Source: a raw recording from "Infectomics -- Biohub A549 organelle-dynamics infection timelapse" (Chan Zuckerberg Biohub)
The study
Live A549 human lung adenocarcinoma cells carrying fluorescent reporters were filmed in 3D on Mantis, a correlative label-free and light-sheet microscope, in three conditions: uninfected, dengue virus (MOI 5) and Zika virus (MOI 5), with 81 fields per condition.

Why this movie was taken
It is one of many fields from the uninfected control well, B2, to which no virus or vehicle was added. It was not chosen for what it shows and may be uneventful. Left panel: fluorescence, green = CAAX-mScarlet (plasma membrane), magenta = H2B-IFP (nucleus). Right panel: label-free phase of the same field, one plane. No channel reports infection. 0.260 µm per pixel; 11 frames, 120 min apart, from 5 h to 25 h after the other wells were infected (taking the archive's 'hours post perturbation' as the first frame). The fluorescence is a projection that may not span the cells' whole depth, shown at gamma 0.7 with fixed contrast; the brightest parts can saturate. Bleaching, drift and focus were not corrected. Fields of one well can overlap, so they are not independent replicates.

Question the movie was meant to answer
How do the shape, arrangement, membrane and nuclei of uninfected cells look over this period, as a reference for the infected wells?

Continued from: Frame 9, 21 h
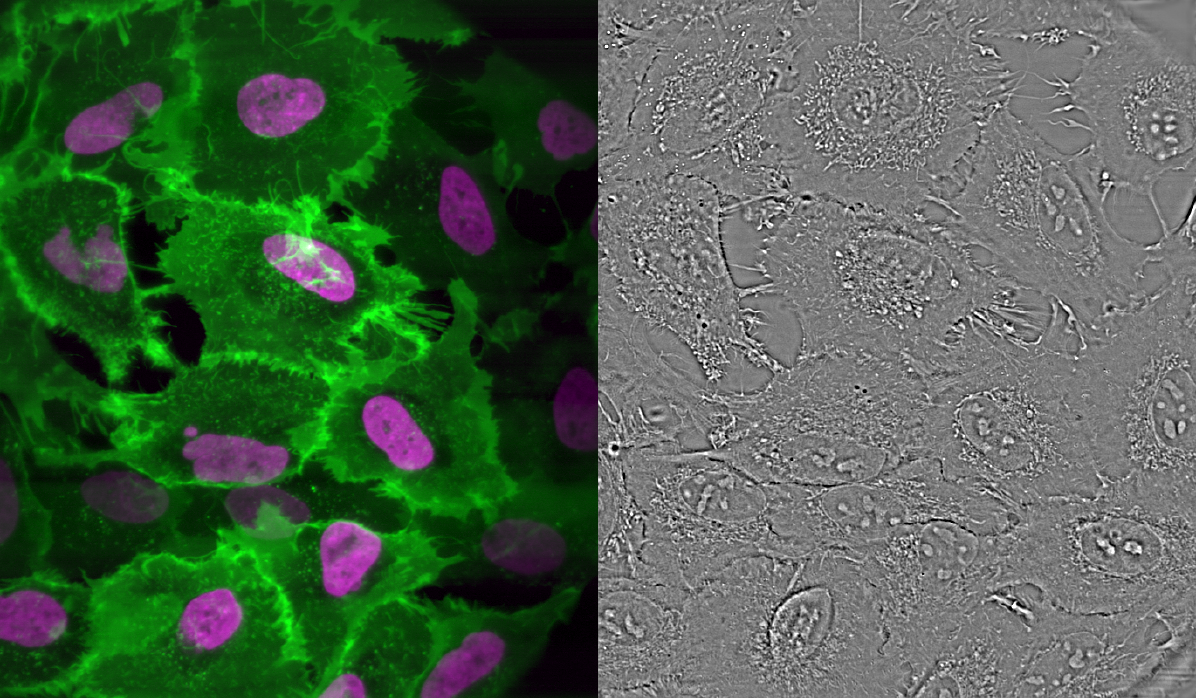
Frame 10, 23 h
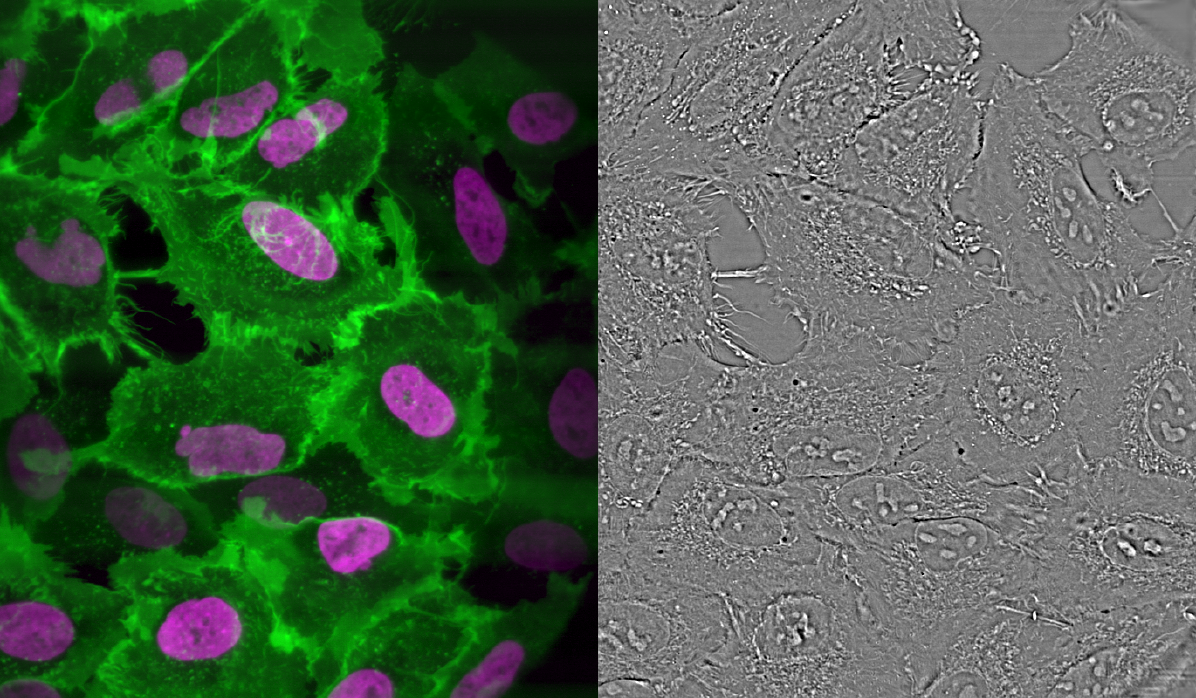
The sheet is gaining a nucleus near the top, probably through division. At 21 h one large, rounded nucleus lay there; in its place are now two interphase nuclei about 19 µm apart, separated by a new CAAX-rich border, and they are its likely daughters. Mitosis fell between frames, so a cell migrating in could also explain one of them. The right-hand likely daughter is strongly waisted beneath a band of CAAX signal, perhaps squeezed by an overlying margin. To their left, the nucleus that was already constricted at 21 h now shows as two lobes partly covered by a CAAX fold, more probably one constricted nucleus than another division.

The left gap widens mainly because the left cell retreats: its nucleus moved about 7 µm away, and its lower protrusion withdrew, leaving a fan of probable retraction fibres and one thick tether. The central cell has meanwhile covered most of its right-hand gap, reversing that retraction. Its CAAX folds moved with its nucleus, favouring its own dorsal membrane over a neighbour's margin.

The H2B bead again touches the lower lobed nucleus but stays compact and brighter than it, so a micronucleus lying against the nucleus remains plausible, as does a bleb.

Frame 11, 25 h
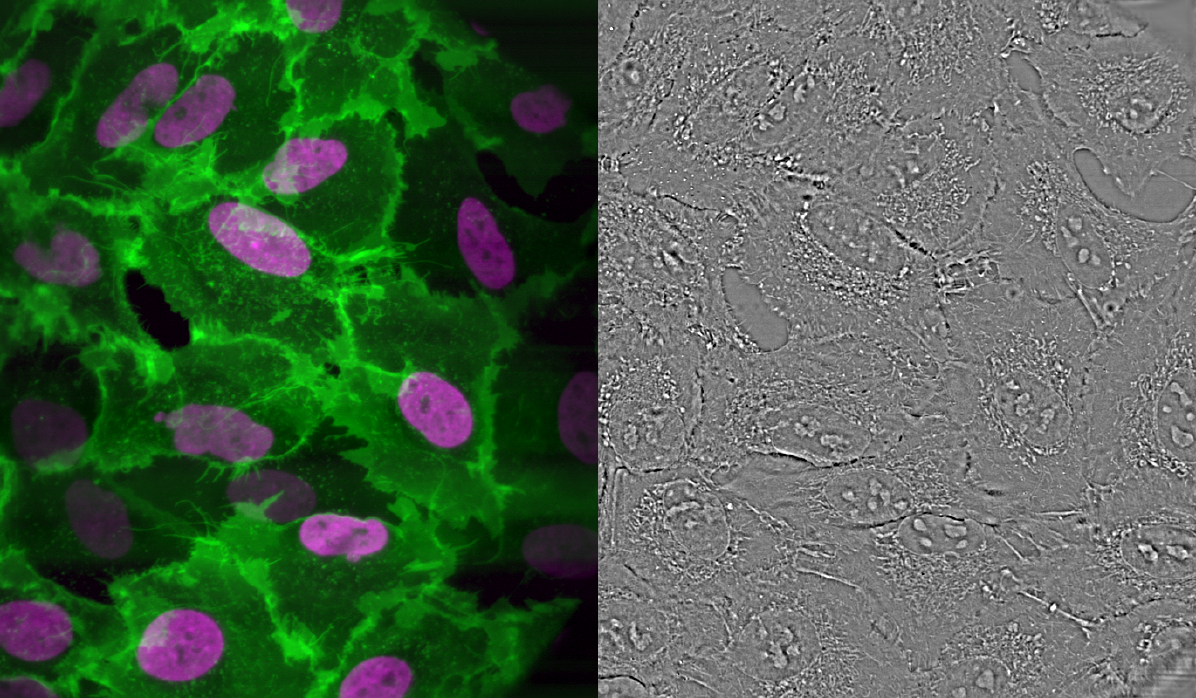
The sheet is re-closing around the central cell, with no mitotic figure visible. That cell's nucleus moved about 8 µm left as its margin advanced into the left gap, probably by lamellipodial spreading, leaving one smaller, scalloped hole. The thick tether is gone and the left cell's retreat has stopped, although its nucleus, the upper lobed one, keeps its deep cleft. At upper right, a smooth-edged gap remains open.

Near the top, the two-lobed nucleus is again one elongated, notched nucleus, supporting a single constricted nucleus over a division. The right-hand likely daughter of the recent division has lost its waist and rounded out, and now lies about 31 µm from its presumed sister. The upper likely daughter of the bottom cell's mitosis is elongated and indented again. Both changes support fluctuating mechanical load.

CAAX over the central nucleus is now mainly a fringed patch reaching its upper border, reviving overlap by a neighbour. The H2B bead persists at the end of the lower lobed nucleus beside a narrow-looking neck, and its H2B has dropped below the nuclear level. That again fits a bleb, but turning or a depth change in the projection could also explain it, so its nature stays unresolved.

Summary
These A549 cells behave as a loosely joined, motile epithelial sheet that divides while it rearranges. From 5 to 25 h, spreading margins, probably driven by lamellipodia, covered bare substrate, while retracting cells opened gaps crossed by CAAX-positive tethers. Nuclei commonly moved 5 to 20 µm in 2 h, and one apparently 33 µm. Contacts loosened on the right from 7 to 13 h, the centre re-closed by 15–17 h, and new holes formed and partly closed from 19 to 25 h. Clearly bare substrate fell from about 4% of the field at 5 h to under 1% at 25 h. The cell called central up to 15 h lies below the one called central from 17 h; they are different cells.

Mitosis was clear at 11 h (flat prometaphase ring), 13 h (rounded cell with a plate at the right edge) and 17 h (rounded cell with compacted chromatin). A probable prophase nucleus was also present at 13 h, and a rounded cell with a bar of H2B at the bottom edge at 9 h was probably mitotic. At all these sites except the 9 h one, flat interphase nuclei, probably the daughters, stood 2 h later. Another division probably fell between 21 and 23 h.

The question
This movie answers partly. Uninfected cells stay mostly broad and flat, with spiked, overlapping CAAX borders, internal puncta, ruffles and shifting gaps (5, 15, 21 and 25 h). Most nuclei are oval with clear nucleoli and a typical projected area of about 230 to 260 µm², but notches, deep lobes and a satellite bead also occur (5, 15, 21 and 25 h), as do mitotic rounding and chromatin condensation (11, 13 and 17 h). None of these features alone should therefore be read as viral. This matters because in other cells a mature Zika replication compartment typically pushes the nucleus into a concave, bean-like shape (PMC8699624), and bean-shaped nuclei occur here without virus. No cell death was established. One small field cannot give control frequencies, 2 h intervals miss most of mitosis, and the projection may hide depth and overlap. H2B is partly saturated at 5 h and the field is unevenly lit, so its level should not be compared across time or place without correction.

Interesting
1. Nuclear irregularity persists in some cells but fluctuates in others. The two lobed nuclei stayed irregular for 20 h, although the lower one smoothed and the upper one's cleft closed and re-opened. The lower one carried an H2B bead from 7 h, which changed from a dim-centred ring (11 to 19 h) to a compact, brighter body (21 and 23 h) and back to a dim one at 25 h. A likely daughter's notch came and went from 19 to 25 h. This could separate lamina or chromosome defects from passing mechanical load. Fluctuation is clear; cause, lineage and whether the bead is a bleb or a micronucleus are uncertain. Test with lamin A/C and B1 staining, DNA-FISH, actomyosin inhibition and faster 3D tracking.

2. Cells differ in mitotic rounding: the 11 h cell stayed broad in prometaphase, while the 13 and 17 h cells rounded strongly. Stage, adhesion or crowding could explain this. The difference is clear, but three cells prove no pattern. Test with 5 min imaging, volume measurement and focal-adhesion markers.

3. Retracting cells probably leave CAAX-rich granular bodies beside gaps (11 h; a granular remnant at 15 h). At about 10 µm across they are larger than single migrasomes, reported at 0.5 to 3 µm (PMC12408842), so retracted margins, shed cell fragments or dying fragments are likelier. Confidence is low; test with annexin V, caspase reporters and faster imaging, with TSPAN4 to check for migrasome clusters.

